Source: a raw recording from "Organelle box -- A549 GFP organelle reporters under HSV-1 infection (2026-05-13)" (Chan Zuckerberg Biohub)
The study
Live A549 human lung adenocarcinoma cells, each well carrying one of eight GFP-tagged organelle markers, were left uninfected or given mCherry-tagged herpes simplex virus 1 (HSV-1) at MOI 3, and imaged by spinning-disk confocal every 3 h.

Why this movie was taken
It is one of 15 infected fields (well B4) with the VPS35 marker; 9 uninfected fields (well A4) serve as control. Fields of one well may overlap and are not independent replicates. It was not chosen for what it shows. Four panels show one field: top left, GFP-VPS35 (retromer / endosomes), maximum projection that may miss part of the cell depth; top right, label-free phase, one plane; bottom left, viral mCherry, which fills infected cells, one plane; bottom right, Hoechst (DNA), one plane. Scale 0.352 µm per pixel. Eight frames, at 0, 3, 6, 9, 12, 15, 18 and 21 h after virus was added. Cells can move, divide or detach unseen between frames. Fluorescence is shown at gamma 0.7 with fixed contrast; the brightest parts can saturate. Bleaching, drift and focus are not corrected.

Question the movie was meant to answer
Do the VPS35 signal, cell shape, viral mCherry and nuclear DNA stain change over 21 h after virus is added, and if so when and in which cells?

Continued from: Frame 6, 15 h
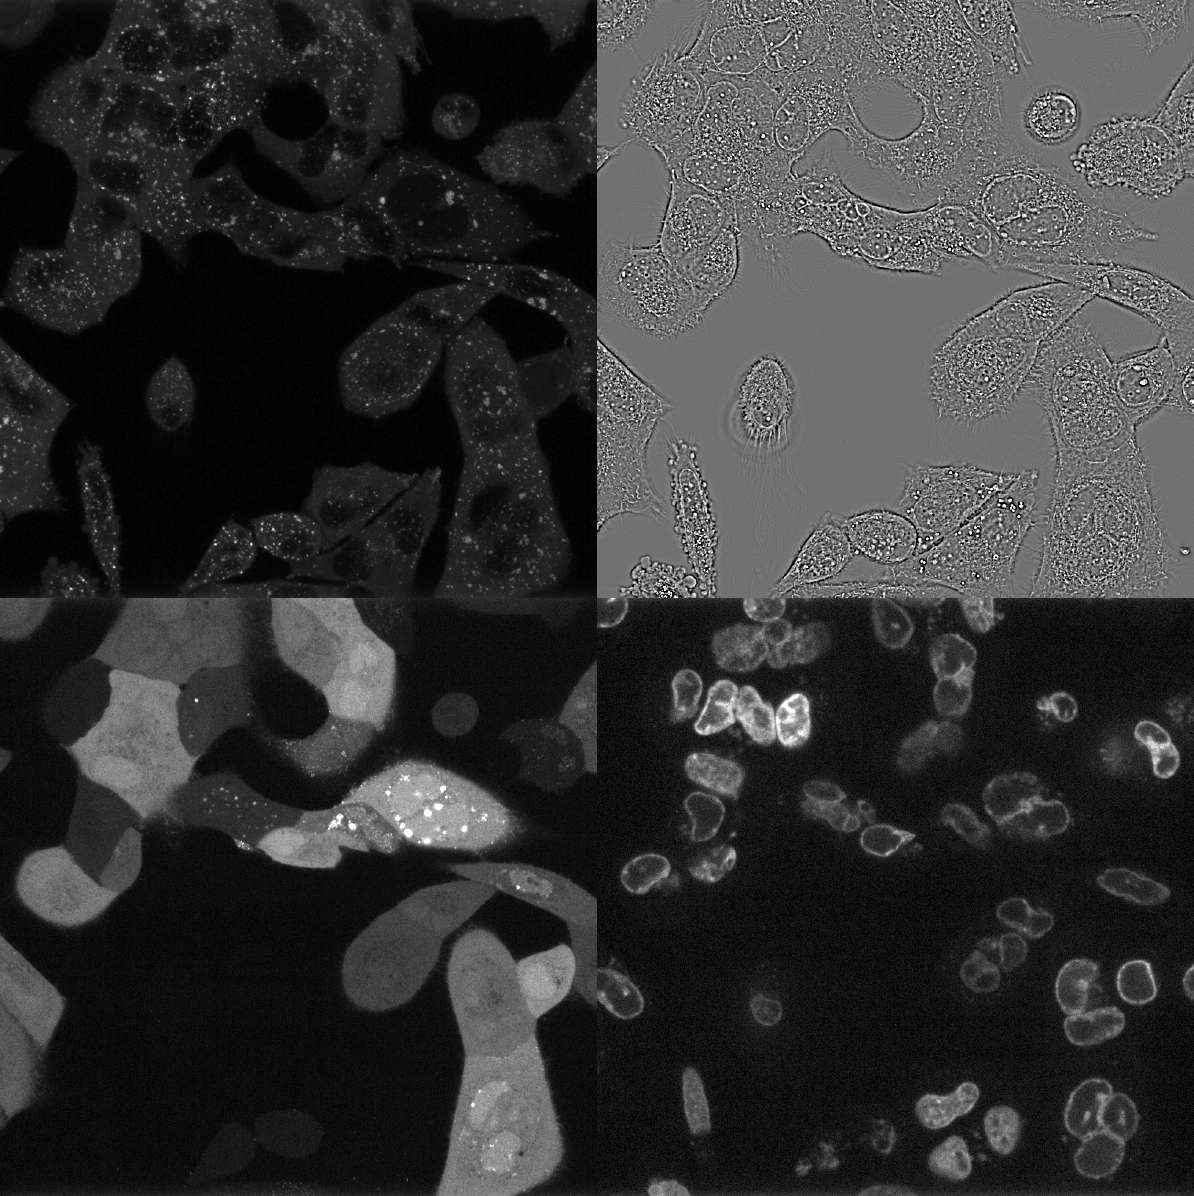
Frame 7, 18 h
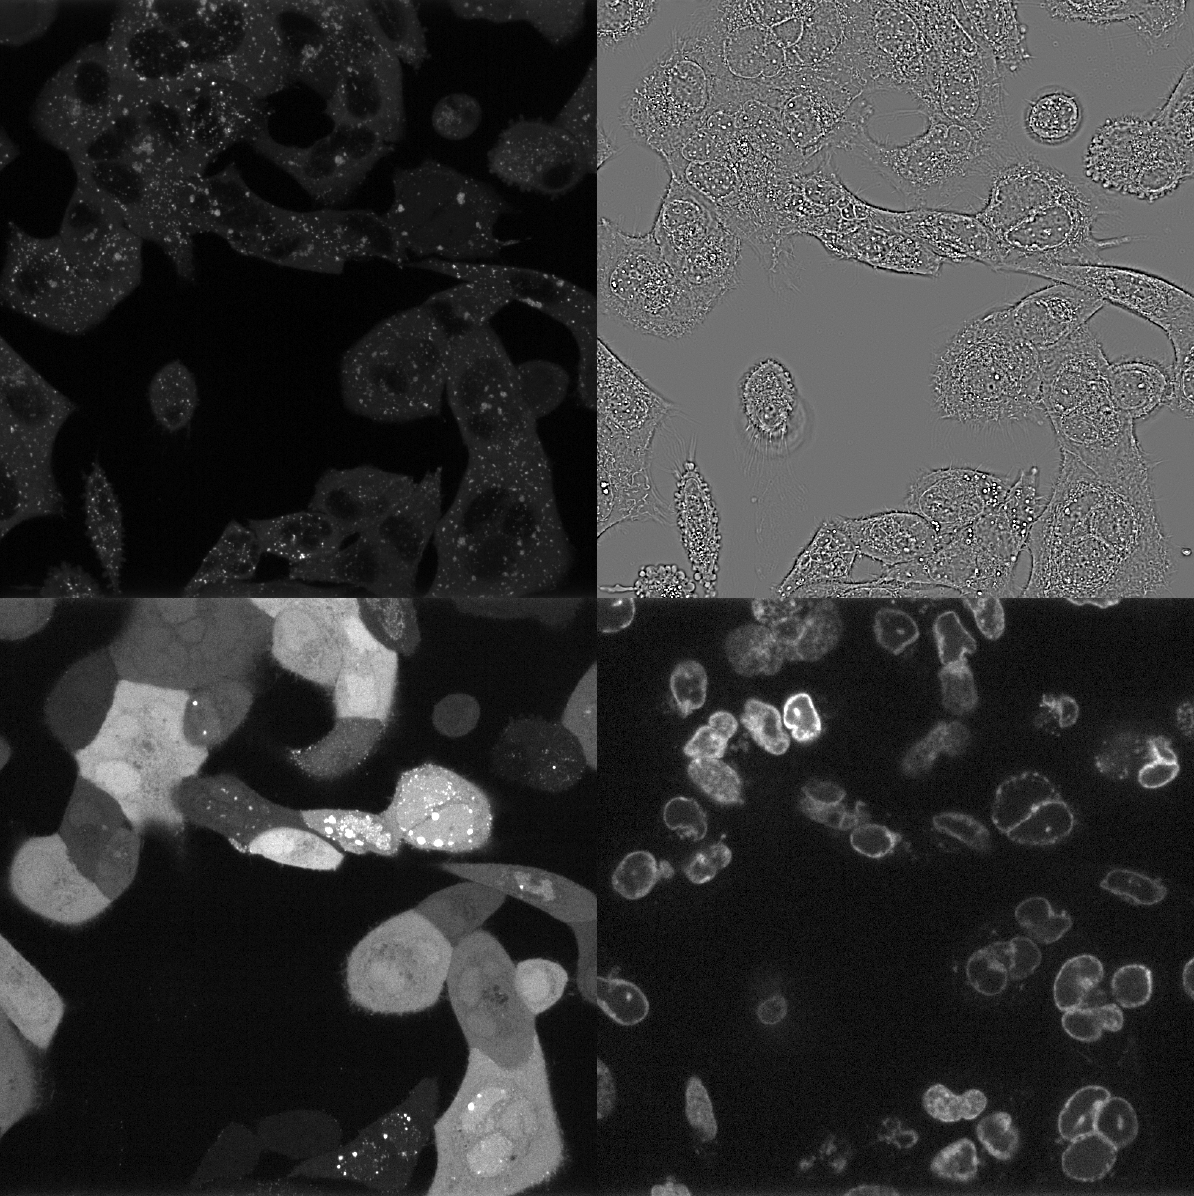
Viral infection is progressing at different stages in neighbouring cells. The brightest cell has drawn in from a tapered shape about 46 µm long to a rounder one of about 37 µm, leaving retraction spikes, so late cytopathic rounding is likely. Its two swollen nuclei press together with thin, beaded chromatin rims. Its mCherry globules now lie mainly along the cell margin and nuclear borders, with many finer puncta, further weakening a purely nuclear reading. In the adjoining cell, the few globules of 15 h have multiplied and enlarged.

Later cells are catching up: the larger of the paired cells beside the lower island brightens sharply and concentrates mCherry in its nuclei. A bottom cell gains bright puncta along the rims of its nuclei over only faint fill while its chromatin becomes patchier, so assemblies need not await high diffuse signal. A few positive cells dim slightly, perhaps through focus or bleaching.

VPS35 remains punctate across the field, but the brightest cell's prominent puncta have roughly halved since 15 h while its compact juxtanuclear bodies persist. Small retromer endosomes may be clustering or losing VPS35 there, though the change of shape could also hide some.

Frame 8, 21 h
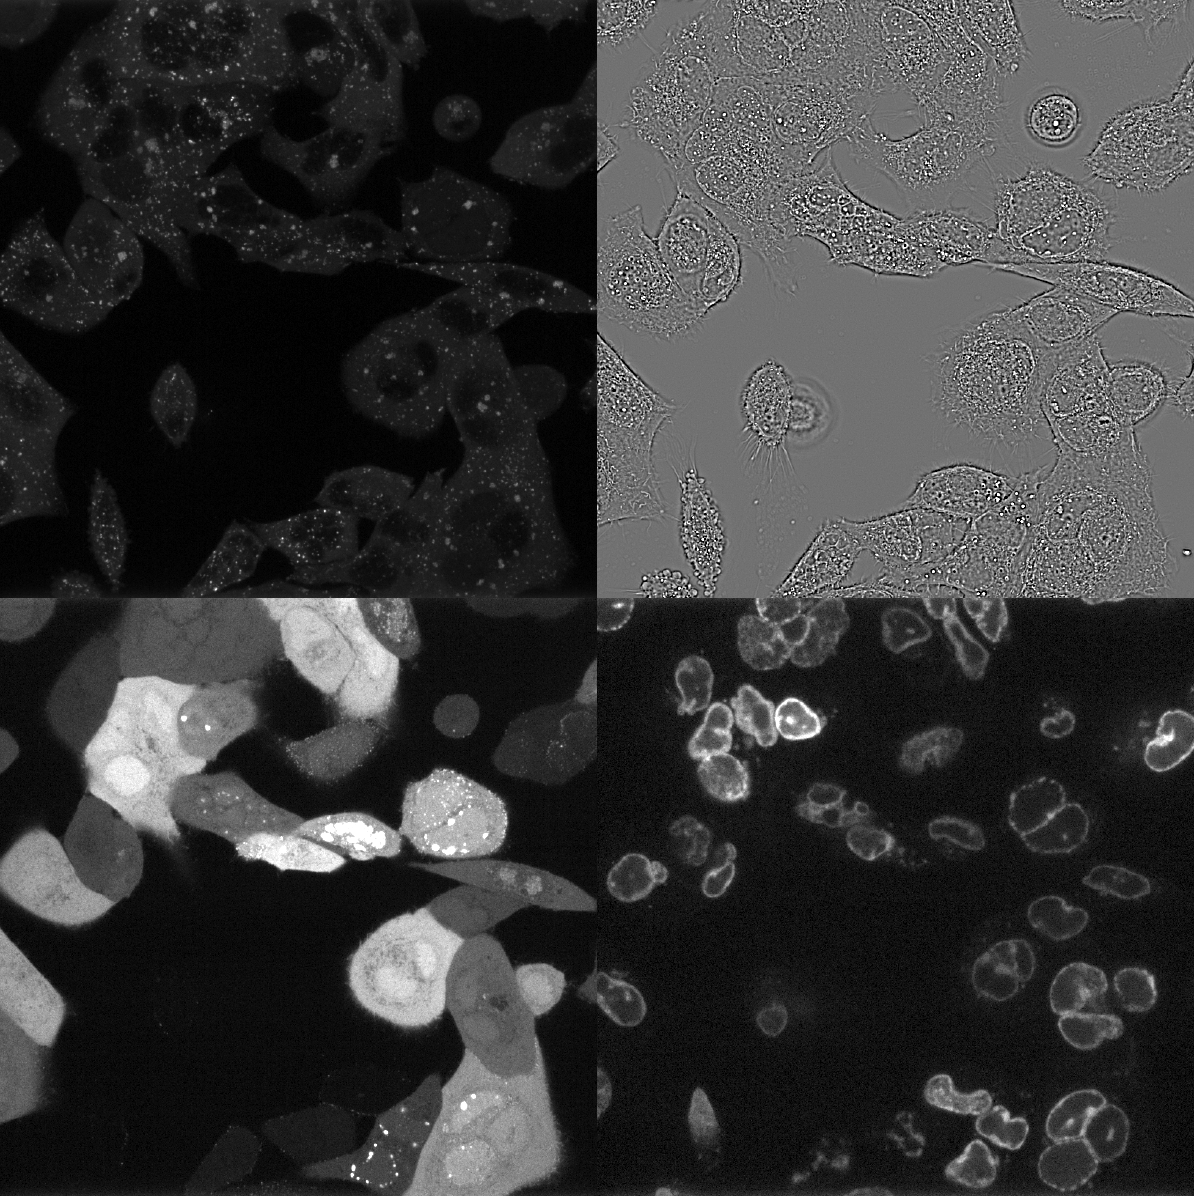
Most infected cells are still attached and accumulating viral protein at 21 h, with no wave of lysis. The larger of the paired cells beside the lower island brightens sharply, its two nuclei still clearly above the cytoplasm. A bright upper-island nucleus intensifies too. In the cell adjoining the rounded one, mCherry globules have merged into a near-continuous mass, mostly within or over its nuclear outline, probably by growth and coalescence, although saturation exaggerates its extent. The rounded cell keeps its swollen, thinly rimmed nuclei, so its rounding persists.

Laggards may be advancing: several bottom nuclei show sharper Hoechst rims and darker interiors although their cells remain dim in mCherry, again loosening the coupling; focus could contribute. The blebbed spindle cell, without detectable mCherry, keeps filled chromatin. Beside the contracted spindle cell, a separate out-of-focus body now stands clear, probably a detached cell.

A blebbed, weakly positive cell right of the upper island has smoothed and respread, so even blebbing can reverse.

VPS35 remains punctate overall, but in many infected cells it is partly gathered into large bodies, often beside the nucleus, among sparser small puncta. The rounded cell again shows few puncta over diffuse signal. Uninfected fields keep their puncta density and lack such coarsening at 21 h, so infection probably regroups retromer endosomes, beyond any bleaching.

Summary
HSV-1 takes over the nucleus of these A549 cells and expresses its genes there, while VPS35 reports retromer on endosomes. At 0 and 3 h no cell showed mCherry, although a few were contracting by 3 h and one had left only a remnant by 6 h. The reporter appeared clearly in two cells at 6 h, about fifteen at 9 h and most by 12 h, so neighbours ran hours apart, as known for HSV-1 in single cells (PMC10901367). Chromatin moved to the nuclear rim, clearly from 9 to 12 h, probably as replication compartments expanded (PMC6832731). mCherry exceeded the cytoplasm in the first positive nucleus from 9 h and in more nuclei by 18 h, and some cells built bright globules. Some infected neighbours probably fused. The earliest strongly bright cell rounded by 18 h and stayed round, but other cells respread and most remained attached, so full lysis did not occur here. Retromer stayed punctate, but its puncta thinned out and partly gathered into large bodies.

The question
The movie, read with uninfected fields, answers most of this. Viral mCherry rises from two cells at 6 h to most by 12 h and is brightest in several cells at 21 h; uninfected fields stay dark. Nuclear DNA marginates: nuclei at least as bright at the rim as at the centre go from none at 0 h to about a third at 9 h and two-thirds at 21 h, against under a fifth in uninfected fields. Coupling to mCherry in single cells is imperfect. Cells contract: coverage falls from about 72% to below 60% by 12 h, while uninfected cells spread. Early contraction therefore probably belongs to infection, although individual shape changes can reverse and some uninfected cells also bleb. VPS35 changes too. GFP dims by about half, against a quarter in uninfected fields; puncta per cell area fall by about a third from 0 to 21 h but hold steady there; and large VPS35 bodies appear in infected cells from 12 h. Bleaching thus explains only part. With one well per condition, and fields that may overlap, attribution to infection is probable rather than proven.

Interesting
1. Viral mCherry coalesces. In the brightest cell, fine puncta at 9 h gave way to large globules at 12 h, which lay mainly at cell and nuclear borders by 18 h; the adjoining cell built a near-continuous mass by 21 h, mostly within or over its nuclear outline. These could be assembly sites, aggregates or condensates. Growth is fairly certain, though saturation exaggerates it; identity is unknown. Identify the tagged protein, then use fast 3D imaging, FRAP and capsid or Golgi markers.

2. Chromatin margination and reporter level are loosely coupled, and cell fusion may be one reason. By 9 h a lower-island territory held one hollowed and two filled nuclei in one even mCherry fill, and between 12 and 15 h a dim upper-island cell merged with its bright neighbour. HSV-1 glycoproteins can fuse cells, especially in syncytial mutants (PMC13556964), but this strain is unknown and A549 cells can be binucleate. Fusion is likely, not certain; image a membrane marker every few minutes, with ICP8.

3. Retromer endosomes regroup. Three infected fields showed three to ten times more large VPS35 bodies per cell area than three uninfected ones at 21 h, with fewer small puncta. Endosomes may cluster or enlarge as the virus draws on endocytic membranes for its envelope (PMC8262985), or host shutoff may deplete VPS35. The change is fairly certain, the cause open; test with EEA1, LAMP1 and Golgi markers and a viral late-gene block.

